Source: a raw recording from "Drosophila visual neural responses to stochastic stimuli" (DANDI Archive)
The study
The authors image neurons of the motion-detection circuit in the optic lobe of living fruit flies viewing visual stimuli, and alter ion channel expression in single cell types to ask how the timing of inputs affects the speed tuning of motion detection. T4 (light edges) and T5 (dark edges) are direction-selective cells.

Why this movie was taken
It is one of many recordings, and was not chosen for what it shows. By its label (T4T5_GC6f_SloRNAi) this female fly is a genetic control: it carries an RNAi transgene against the potassium channel slowpoke (slo) but no driver for a target cell type. T4 and T5 express GCaMP6f, brighter when calcium rises. Two-photon imaging, 930 nm. Left panel: fluorescence, fixed contrast. Right panel: dF/F against each pixel's 25th percentile in the clip, black -38.0% to white +414.2%, dim pixels damped. Clip 0 to 59.69 s, 195 frames, each averaging 4 raw frames (about 0.31 s, assuming 13 Hz; a series header says 3 Hz, taken as an error), from the first 780 of 12762 raw frames. Smoothed by 1 px; apparently already motion-corrected, so black margins or jumps may occur; bleaching uncorrected. Stimulus content and times are not stored; stripes or uniform flicker are probably stray stimulus light. Scale not recorded; the view may be rotated or mirrored.

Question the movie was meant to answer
Does calcium in T4 and T5 neurons of this control fly change during the visual session, and if so where and when?

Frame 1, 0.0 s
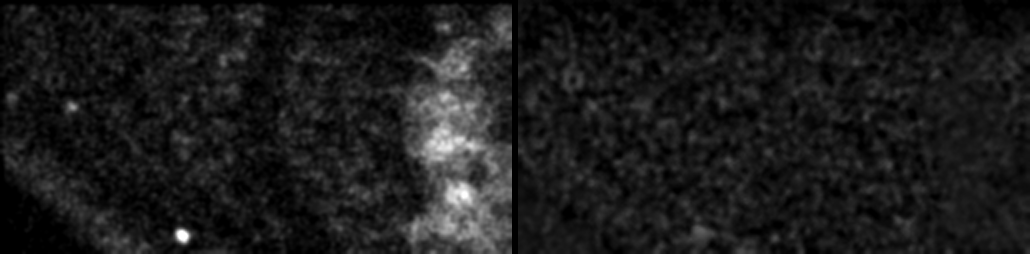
T4 and T5 neurons are at or near their calcium floor as the clip opens. The dF/F map shows only fine, unstructured grain, most of it probably photon noise, with no coherent patch of raised GCaMP6f. The bright, lumpy zone along one flank of the tissue is equally flat in dF/F, so its brightness reflects abundant indicator, in densely packed processes or cell bodies, rather than a response. The dimmer expanse beside it is probably neuropil, perhaps lobula plate, but the frame cannot settle that. The compact bright spot near the tissue edge could be a cell body, a neurite in cross-section or autofluorescence.

From other work, T4 dendrites in the medulla and T5 dendrites in the lobula compare differently timed inputs from neighbouring points in visual space, T4 for light edges and T5 for dark. Each cell prefers one of four directions, and its axon ends in the matching lobula plate layer. Preferred motion depolarises the cell and opens voltage-gated calcium channels, which brightens GCaMP6f.

Slo is a calcium-activated potassium channel that helps repolarise neurons. Without a driver its RNAi should be silent, so this fly should show how the circuit responds with normal input timing.

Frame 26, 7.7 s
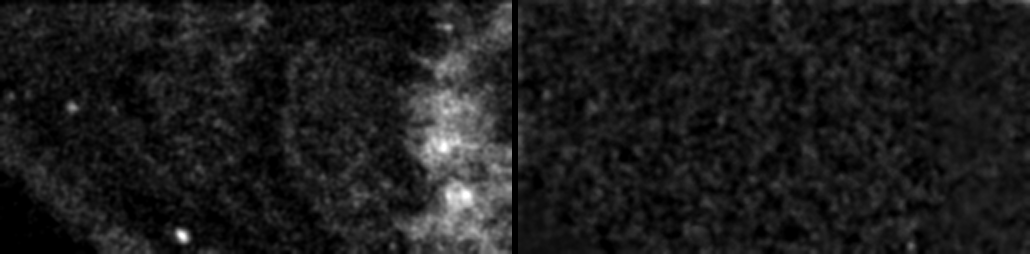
T4 and T5 neurons stay near their calcium floor for these 7.7 s. Neither the dim expanse nor the bright lumpy zone shows a coherent, sustained rise in GCaMP6f, and the flicker among the lumps is no larger than frame-to-frame noise. Either no effective motion is reaching these cells' receptive fields, or any responses are too small or too sparse to clear the noise. T4 and T5 axons are known to stay fairly quiet without moving edges, so this silence fits a normal resting circuit, but without stimulus times it cannot be called a failure to respond.

One correction: the compact spot at the tissue edge was faintly raised in dF/F at the start and lost that excess by about 5 s. Slow drift in focus or bleaching is likelier than calcium leaving a neuron.

A thin process leaving one lump toward the dim expanse could be a neurite from a cell-body cluster, though a bundle of axons would look similar.

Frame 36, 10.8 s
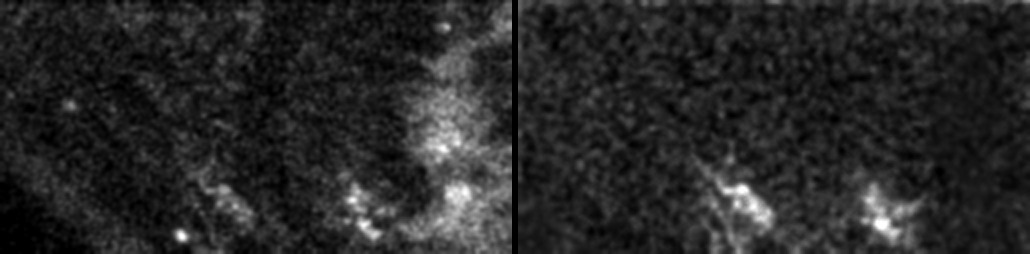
T4 and T5 neurons now produce their first clear calcium response, in two separate places at once. GCaMP6f is flat at 10.2 s, first rises at 10.5 s in two small neurite groups, and by 10.8 s is several-fold up in two compact, branched patches within the dim expanse, one mid-expanse and one beside the bright lumpy zone. The lumps and the tissue-edge spot hold their places and do not brighten with them, so tissue movement is an unlikely cause.

Since about 8.3 s a faint background has also been climbing steadily everywhere, even outside the tissue, so it is probably stray light from a screen growing brighter. An abrupt, local neurite rise during that climb fits a light edge crossing a small part of the fly's visual field and opening voltage-gated calcium channels in the few columns that see it. Light edges drive T4 rather than T5 in other work (PMC5582866), so these neurites are probably T4. The two patches could be the same columns in two lobula plate layers, or dendrites and axon terminals in different neuropils; one plane cannot decide.

The active, thread-like processes strengthen the reading of the dim expanse as neuropil holding quiet T4/T5 neurites, and the flat lumps fit cell bodies better than responding terminals.

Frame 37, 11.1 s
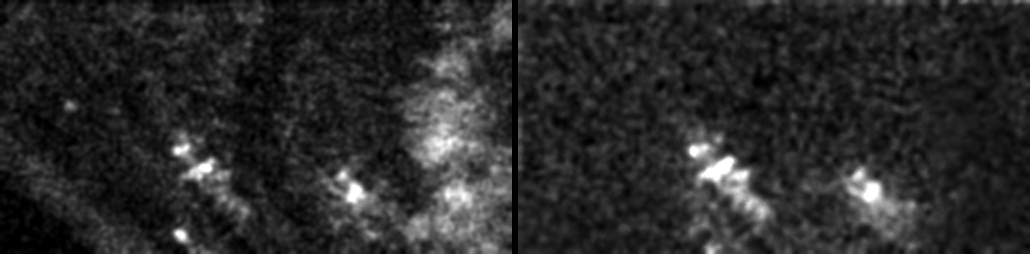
T4 and T5 neurons are passing the response from one group of neurites to the next, and both active patches advance together. In 0.3 s, peak GCaMP6f in the mid-expanse patch moves along its strip into neurites that were barely raised at 10.8 s, while the group that led then fades to a dimmer trail. The patch beside the lumpy zone shifts the same way, away from the lumps. The lumps and the tissue-edge spot stay put, so tissue movement does not explain it.

T4 and T5 are known to be arranged retinotopically, so an edge sweeping across the visual field should recruit neighbouring columns in turn. The trail probably reflects calcium clearance and GCaMP6f's own decay in columns already passed. The parallel advance strengthens the idea that both patches map the same part of visual space in two layers or neuropils. A static flash is unlikely, because the background light has climbed gradually for almost 3 s instead of stepping up. That brightening also makes T4, the light-edge cell, the likelier source, although the label itself cannot tell T4 from T5.

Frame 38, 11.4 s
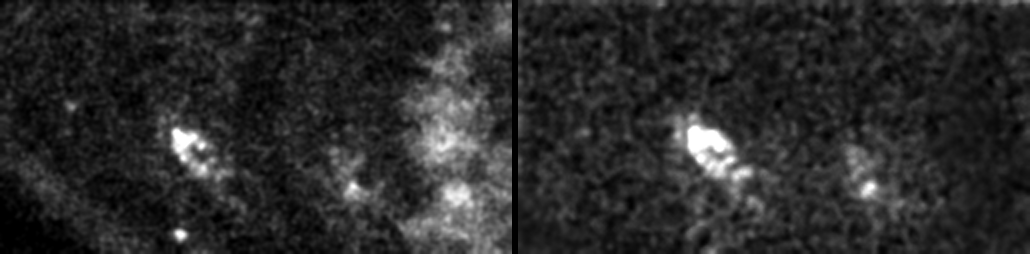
T4 and T5 neurons farther along the mid-expanse strip are now taking over the response, and it strengthens as it moves. Neurites at the leading end, where only a small group was active at 11.1 s, now form one broad, intense patch that exceeds the map's 414% ceiling. The neurites that peaked 0.3 s ago have dropped to a broken, beaded trail, and the oldest part is nearly back to baseline. Successive recruitment over three frames in one direction favours a moving edge over a single synchronous flash. The decay behind it probably combines calcium extrusion with the indicator's off-rate.

The patch beside the lumpy zone has lost nearly half its total signal, but it too has moved on: one small bright spot remains at its rear, with a fainter haze ahead of it. It therefore still advances in parallel with the strip, only more weakly. Its neurites could be less well driven, or its next ones could lie partly outside this plane.

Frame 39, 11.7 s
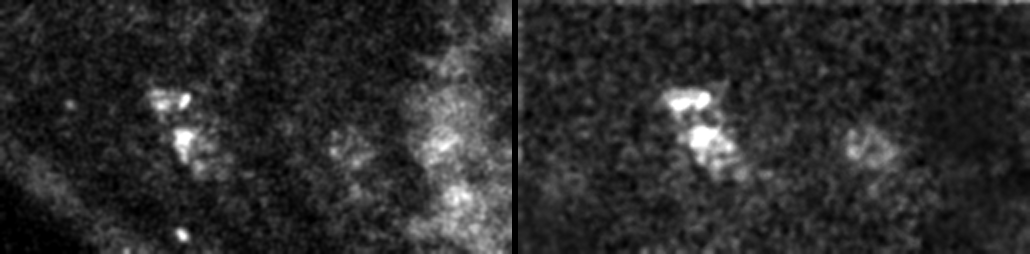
T4 and T5 neurons still farther along the mid-expanse strip have joined the response, so the wave of calcium takes another step in the same direction. Neurites that were only faintly raised at 11.4 s now form a second intense group in GCaMP6f, with a barely active gap between it and the group that led before. That older group is shrinking to a compact core as its trailing side dims. The gap suggests that recruitment proceeds in discrete steps, probably column by column or terminal by terminal, with the intervening neurites out of plane or weakly driven. Both groups being bright at once could reflect overlapping drive, calcium not yet cleared, or two peaks falling in turn within one 0.3 s averaged frame.

Beside the lumpy zone, the bright spot has faded while the haze ahead of it has strengthened into a diffuse patch. This set is still advancing in parallel, only more weakly, which allows a shared retinotopic map in two layers or neuropils.

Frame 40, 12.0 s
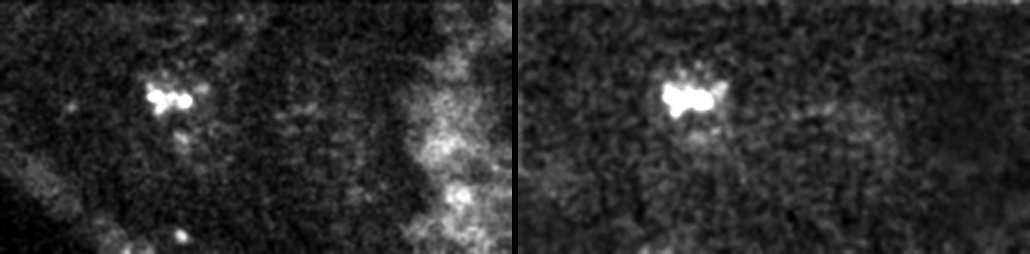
T4 and T5 neurons of the newest group now carry almost all the response, while the group behind them has nearly switched off. At the leading end of the mid-expanse strip, two clusters of neurites that were separate at 11.7 s have merged into one mass in GCaMP6f beyond the map's ceiling, and a short side branch has brightened. The front itself has barely advanced, with only faint specks ahead, so calcium is building in columns already recruited. The next columns may be out of plane, or not yet reached.

The older group has dropped from the ceiling to a faint residue in 0.3 s, so drive there has probably ended, leaving extrusion and GCaMP6f's fast off-rate to finish. Both groups probably looked bright together at 11.7 s because they peaked in turn within one averaged frame.

The patch beside the lumpy zone has thinned to a weak, spread haze. That haze lies farther along than the 11.7 s patch, so this set still advances with the strip, but with little calcium in this plane.

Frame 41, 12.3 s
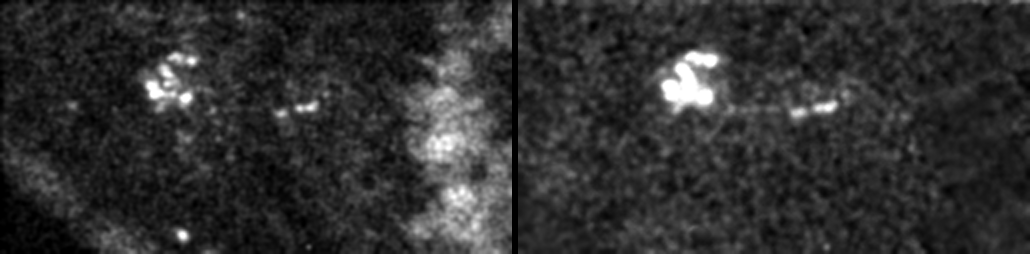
T4 and T5 neurons beyond the stalled front have now been recruited, so the wave has taken a further step. Neurites that were faint specks at 12.0 s exceed the GCaMP6f map's ceiling, as a curved branch joined to the older mass and a separate pair of swellings beyond it. The pause was therefore probably the edge not yet having reached these columns. In raw fluorescence the older mass has broken into smaller, dimmer spots, and the residue behind it is gone, so calcium is falling at the rear as it rises ahead.

Between this strip and the lumpy zone, a short row of varicosities has lit up within the former haze, so the second set is still responding. A faint thread, weak but clearly above the surrounding grain, links the two sites across the darker strip. It could be an axon or cell-body fibre joining parts of the same cells, since T4 and T5 cell-body fibres cross the whole lobula plate (PMC6797552). That would favour shared columns over two independent populations, though neurites from different cells may simply align.

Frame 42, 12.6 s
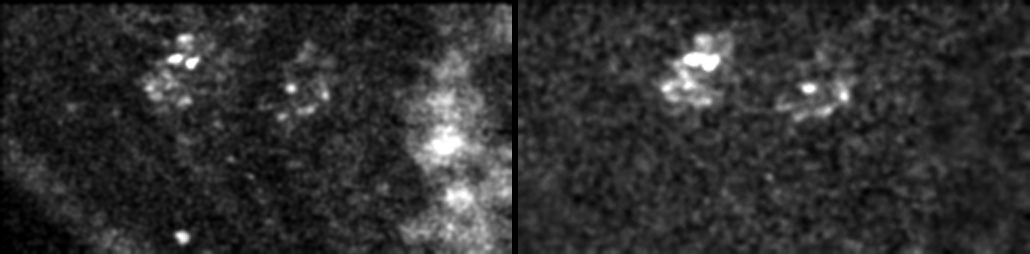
T4 and T5 neurons at the front of the mid-expanse strip still hold high calcium, while those just behind have lost most of their drive. The pair of swellings recruited at 12.3 s stays above the GCaMP6f map's ceiling, and a weaker patch has appeared beyond it, so the wave is starting another step. The older mass has fallen to a broken network of dim branches in 0.3 s, again fitting drive that ends once the edge has passed, followed by rapid clearance and indicator decay.

The second set has advanced the same way: its row of varicosities has dimmed to a faint arc, while a compact spot and a short segment farther along have brightened. This renewed parallel step strengthens the reading of two retinotopic maps of similar visual space, in different layers or neuropils. The thread between the sites is weaker but still present, which makes a real fibre likelier than noise.

One lump of the bright zone has now brightened by about a quarter, more than the rise in background light explains. If it is a T4 or T5 cell body, this could be a small somatic echo of the neurite response, though a brief focus shift is not excluded.

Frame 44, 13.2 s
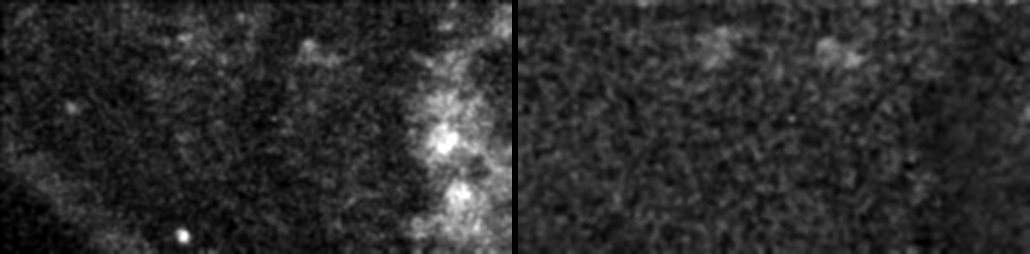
T4 and T5 neurons have lost almost all of their calcium signal, so the response that began at about 10.5 s ends after roughly 2.7 s. It ends in two stages. At 12.9 s the mid-expanse pair is dimming while the weaker patch beyond it grows slightly, completing a last, weak step; the second set likewise steps into a small cluster of swellings farther along. By 13.2 s GCaMP6f at both sites is only a faint haze over these most recently active neurites. Such a quick fall suggests that drive stopped, leaving calcium extrusion and the indicator's decay to finish.

Both sites fading together suggests a shared cause. The background light stopped climbing at about 12.3-12.6 s, so the light edge had probably just reached the end of its path. Adaptation alone is less likely, because the last neurites had only just been recruited.

The lump that had begun to brighten peaks at 12.9 s, about a third above its usual level, and falls back within about 0.6 s. This brief rise at the wave's end, without matching sideways movement, could be weak calcium entry in a cell body, though a focus shift remains possible.

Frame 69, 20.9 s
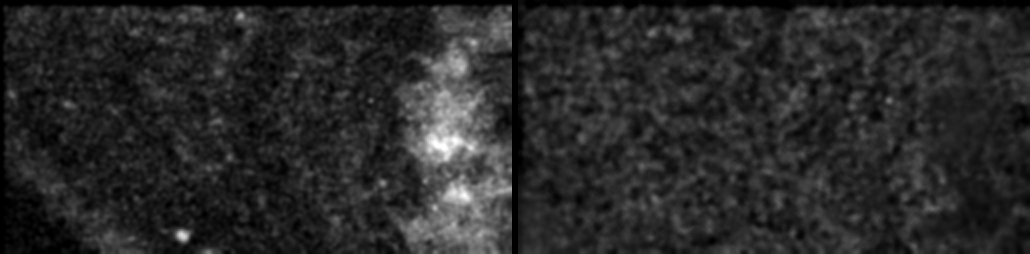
T4 and T5 neurons have returned to their calcium floor and stay there. The faint GCaMP6f haze left at both sites at 13.2 s is almost gone by 13.5 s and absent by 13.8 s, and no coherent patch replaces it through 20.9 s. The last calcium was therefore cleared within about 0.6 s, with no lingering plateau or rebound. This supports the earlier reading that drive had stopped, leaving extrusion and indicator decay to finish, and makes ongoing spontaneous activity an unlikely source of the wave.

The background light stays high for nearly all of this 7 s quiet, so the screen is probably bright and steady. The neurons are silent although more light reaches the fly than during the dark opening seconds, as expected of cells that report motion and not brightness. Motion that these columns do not see or do not prefer would look the same.

By 20.9 s the lumps have changed outline and there is weak mottling along their border with the neuropil. The frame margin has shifted too, so small tissue movement or a focus change is likelier than a new response there.

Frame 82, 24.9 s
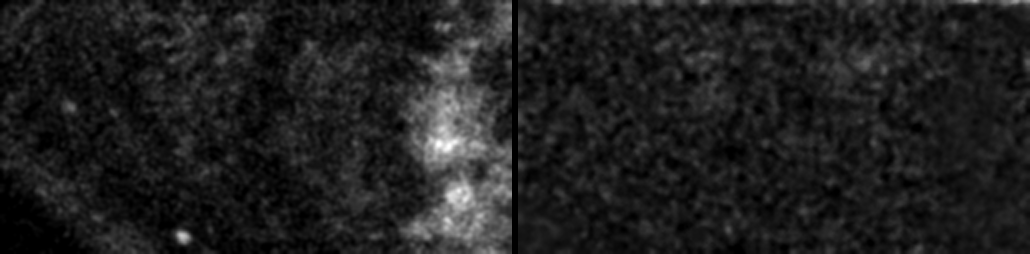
T4 and T5 neurons respond a second time, about 12 s after the first wave began, but more weakly. At 22.5 s GCaMP6f flashes along one thin oblique process on the tissue-edge side of the neuropil, then halves by 22.8 s. A travelling wave follows in both neurite bands. Activity appears beside the lumpy zone at 22.8 s and in the farther band at 23.1 s, then passes to a branched group by 23.7-24.0 s and to swellings beyond it by 24.6 s, away from the compact tissue-edge spot. The band beside the lumpy zone moves the same way, and only faint haze remains by 24.9 s.

The background light began to fall at about 21 s and keeps falling, so the screen is probably being swept by a dark edge, which would drive T5 rather than T4 (PMC5582866). The wave nevertheless runs through nearly the same neurites as the first, in the same direction. This fits T4 and T5 axons of matching preferred direction ending together in one lobula plate layer. The weaker response could mean that T5 is less well driven here or sampled poorly by this plane.

The thin process could be an axon, or T5 dendrites in the lobula; it is separate from the travelling wave.

The border mottling at 20.9 s vanished by 21.5 s, so it was not a sustained response.

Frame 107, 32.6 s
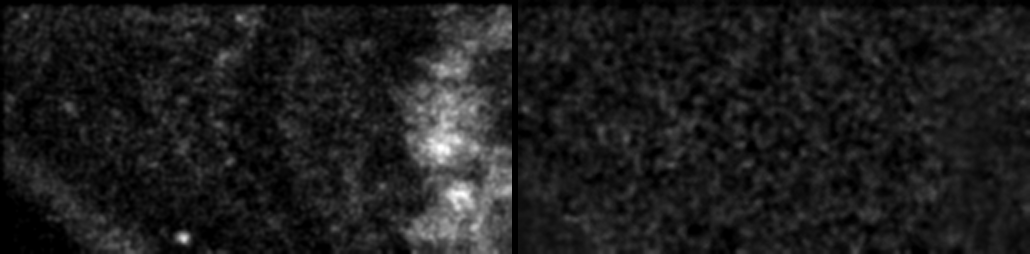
T4 and T5 neurons are back at their calcium floor and stay there, so the second response, like the first, leaves no plateau, rebound or spontaneous wave. The faint GCaMP6f haze remaining at the second site at 24.9 s is gone by 25.2 s, and nothing coherent replaces it through 32.6 s. The last calcium therefore clears within about 0.3 s, again suggesting that drive stopped and that calcium extrusion and indicator decay finished quickly.

The background light reaches its low level at about 25.5-26 s and stays there until about 32 s, so the screen is probably dark and unchanging. This silence of more than 7 s matches the one under steady bright light, so these neurons stay quiet at either constant level and respond while the light is changing.

Resting GCaMP6f forms two faint bands in the neuropil with a darker strip between them, which modestly supports two separate layers or neuropils. The bright lumps remain flat, still consistent with cell bodies rather than responding terminals.

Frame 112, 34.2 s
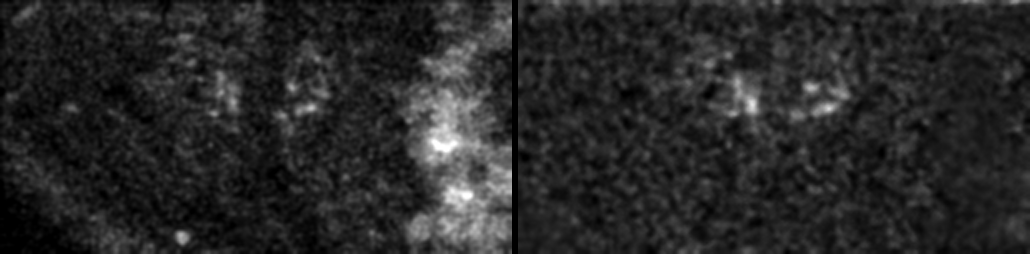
T4 and T5 neurons respond a third time, and calcium now travels roughly opposite to the second wave, toward the side holding the compact tissue-edge spot. After silence at 33.2 s, GCaMP6f rises at 33.5 s in a compact spot and short branch near the field margin, in the neurite band closer to the lumpy zone. That activity becomes a branched fan at 33.8 s, then an arc of varicosities farther along by 34.2 s. The other band shows only weak haze until a small cluster brightens beside the arc at 34.2 s. Parts of the lumpy zone brighten slightly, by roughly a tenth to a quarter, too little and too broadly to explain the neurite wave.

The background light has been climbing since about 32.3 s, so this is probably a light edge moving the other way, seen mainly by T4. Onsets about 11-12 s apart favour repeated stimuli over spontaneous activity. In the band farther from the lumpy zone, the cluster lies nearer the darker strip than the neurites active in the first two waves. Known layering puts opposite preferred directions in adjacent lobula plate layers (PMC5582866), so these may be terminals of the opposite subtype. The two bands are again active side by side, supporting matched retinotopic maps.

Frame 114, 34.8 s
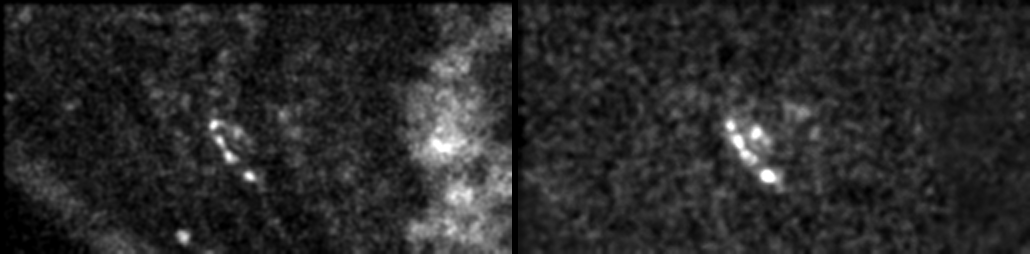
T4 and T5 neurons in the band farther from the lumpy zone now carry the third response, while the other band has nearly switched off. At 34.5 s both bands are active: GCaMP6f fills a short rod-like process ending in a knob on the lumpy-zone side, and a bright swelling and a short curved branch on the other. By 34.8 s the rod is only faint haze, whereas the swelling has held its place and become the first of a chain of beads running onward in the wave's direction, the farthest above the map's ceiling.

The beads could be varicosities along one axon terminal, which would explain their brightening almost together, or neighbouring terminals in adjacent columns. The direction still fits an edge moving opposite to the second wave.

The band beside the lumpy zone led at 33.5 s, the two were comparable at 34.2-34.5 s, and the farther band now dominates. A balance that changes this fast is poorly explained by a fixed difference in cell type; which terminals lie in this plane is likelier.

The rod looks like the row of varicosities that lit at 12.3 s, during motion the other way, so not every neurite here responds to one direction only.

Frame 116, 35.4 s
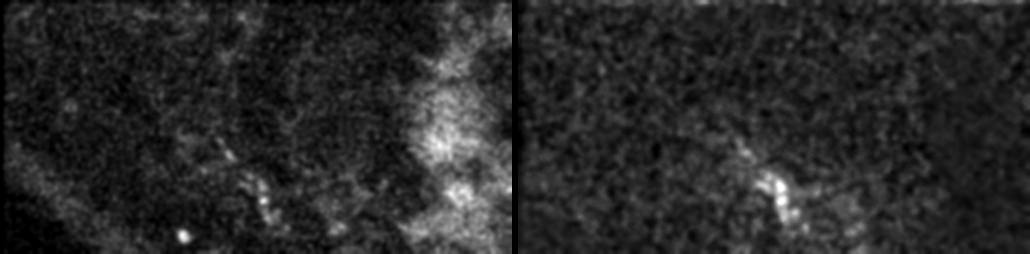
T4 and T5 neurons keep passing the third response along the band farther from the lumpy zone, now as a stepwise handover and with falling strength. By 35.1 s the rearmost bead of the chain and the curved side branch have faded, while GCaMP6f fills a segment past the old front beyond the map's ceiling. By 35.4 s that chain is a faint trail, and a fresh arc of swellings farther on carries the signal, with only two of them near the ceiling.

Beads that switch on and off in turn look more like neighbouring terminals or columns crossed by a moving edge than one axon terminal. The path runs along the band, next to but separate from the track of the first two waves.

The band beside the lumpy zone regains weak haze at 35.1 s, which lies farther along by 35.4 s. This modestly supports matched retinotopic maps. The weaker front suggests that the drive is waning or the active terminals are leaving the plane.

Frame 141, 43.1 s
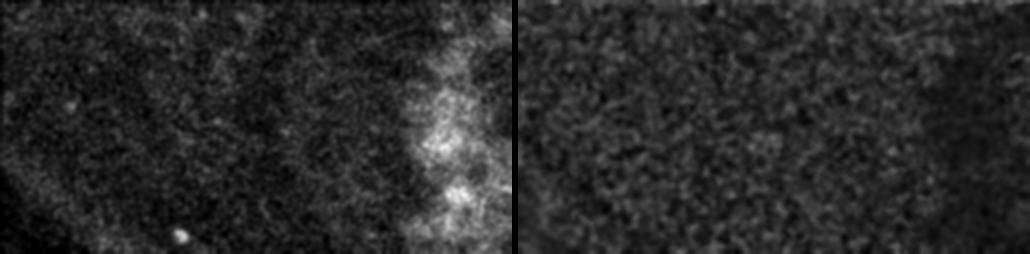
T4 and T5 neurons have finished their third response and returned to their calcium floor. At 35.7 s both bands still take one last, weaker step, which carries the activity to the field margin on the side of the compact tissue-edge spot. Only scattered haze is left at 36.0 s and almost none at 36.3 s, so the last-active neurites clear within about 0.6 s, leaving no plateau or rebound. Because the wave reaches the margin of the view, its end here probably means that the active columns have left the imaged area. Drive elsewhere may have continued: the background light keeps rising until about 38 s.

No coherent patch appears from 36.6 to 43.1 s, while the background stays high. This third silence again shows neurons at rest under steady light, which fits pauses between stimuli better than spontaneous waves. The small patch of neuropil that looks slightly raised at 43.1 s is no stronger than the grain in other quiet frames, so it is probably noise.

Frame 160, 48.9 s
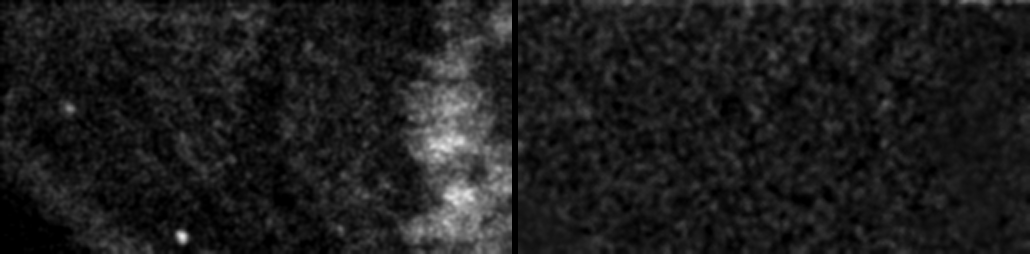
T4 and T5 neurons give a fourth, sparse calcium response that travels in the third wave's direction. It starts at 45.8 s as a small group of branches in the band beside the lumpy zone, near where the third wave began. By 46.5 s GCaMP6f is high in one compact swelling of the farther band, and by 46.8 s in another farther along, beyond the map's ceiling. At 47.1 s that swelling is fading while a short oblique process lights opposite it across the darker strip. Only weak specks farther on remain at 47.4 s, and both bands are at their floor by 48.0 s.

The background light falls from about 44.5 s to about 49.5 s, so this is probably a dark edge moving the third wave's way, and a T5 response. In the farther band its neurites lie mostly on the third wave's track and hardly at all on the first wave's, so the track follows direction more than light or dark. As in the second wave, the presumed dark edge evokes less calcium than the light edge. Onset about 12 s after the third response favours repeated stimuli over spontaneous activity.

A lump at the field margin brightens twice, by up to 40%, at 45.5-46.2 and 47.1-47.7 s. That could be slight movement at the edge of the view or weak cell-body calcium.

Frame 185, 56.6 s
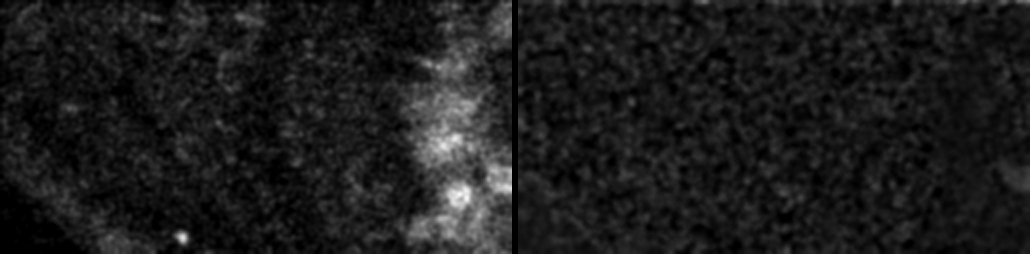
T4 and T5 neurites in both bands stay at their calcium floor, with no coherent GCaMP6f rise in any frame from 48.9 to 56.6 s. The background light is low and steady from about 50 s until about 56 s, so the screen is probably dark and nothing moves on it. Responses have started roughly 11-13 s apart, so this silence fits a pause between stimuli.

The one slow change is in the lumpy zone, where a single lump at the field margin, which had flickered up before, brightens from about 50 s, peaks at 53.2 s roughly 85% above its earlier level, and has lost more than half of that gain by 56.6 s. That is far slower than the neurite responses, and it involves no handover between neighbours. The adjacent lump also becomes rounder and more compact without a clear dF/F rise, so a small focus shift bringing different parts of these structures into the plane is likelier than calcium entry, though a slow rise in one cell body remains possible. Their rounded outlines modestly strengthen the cell-body reading.

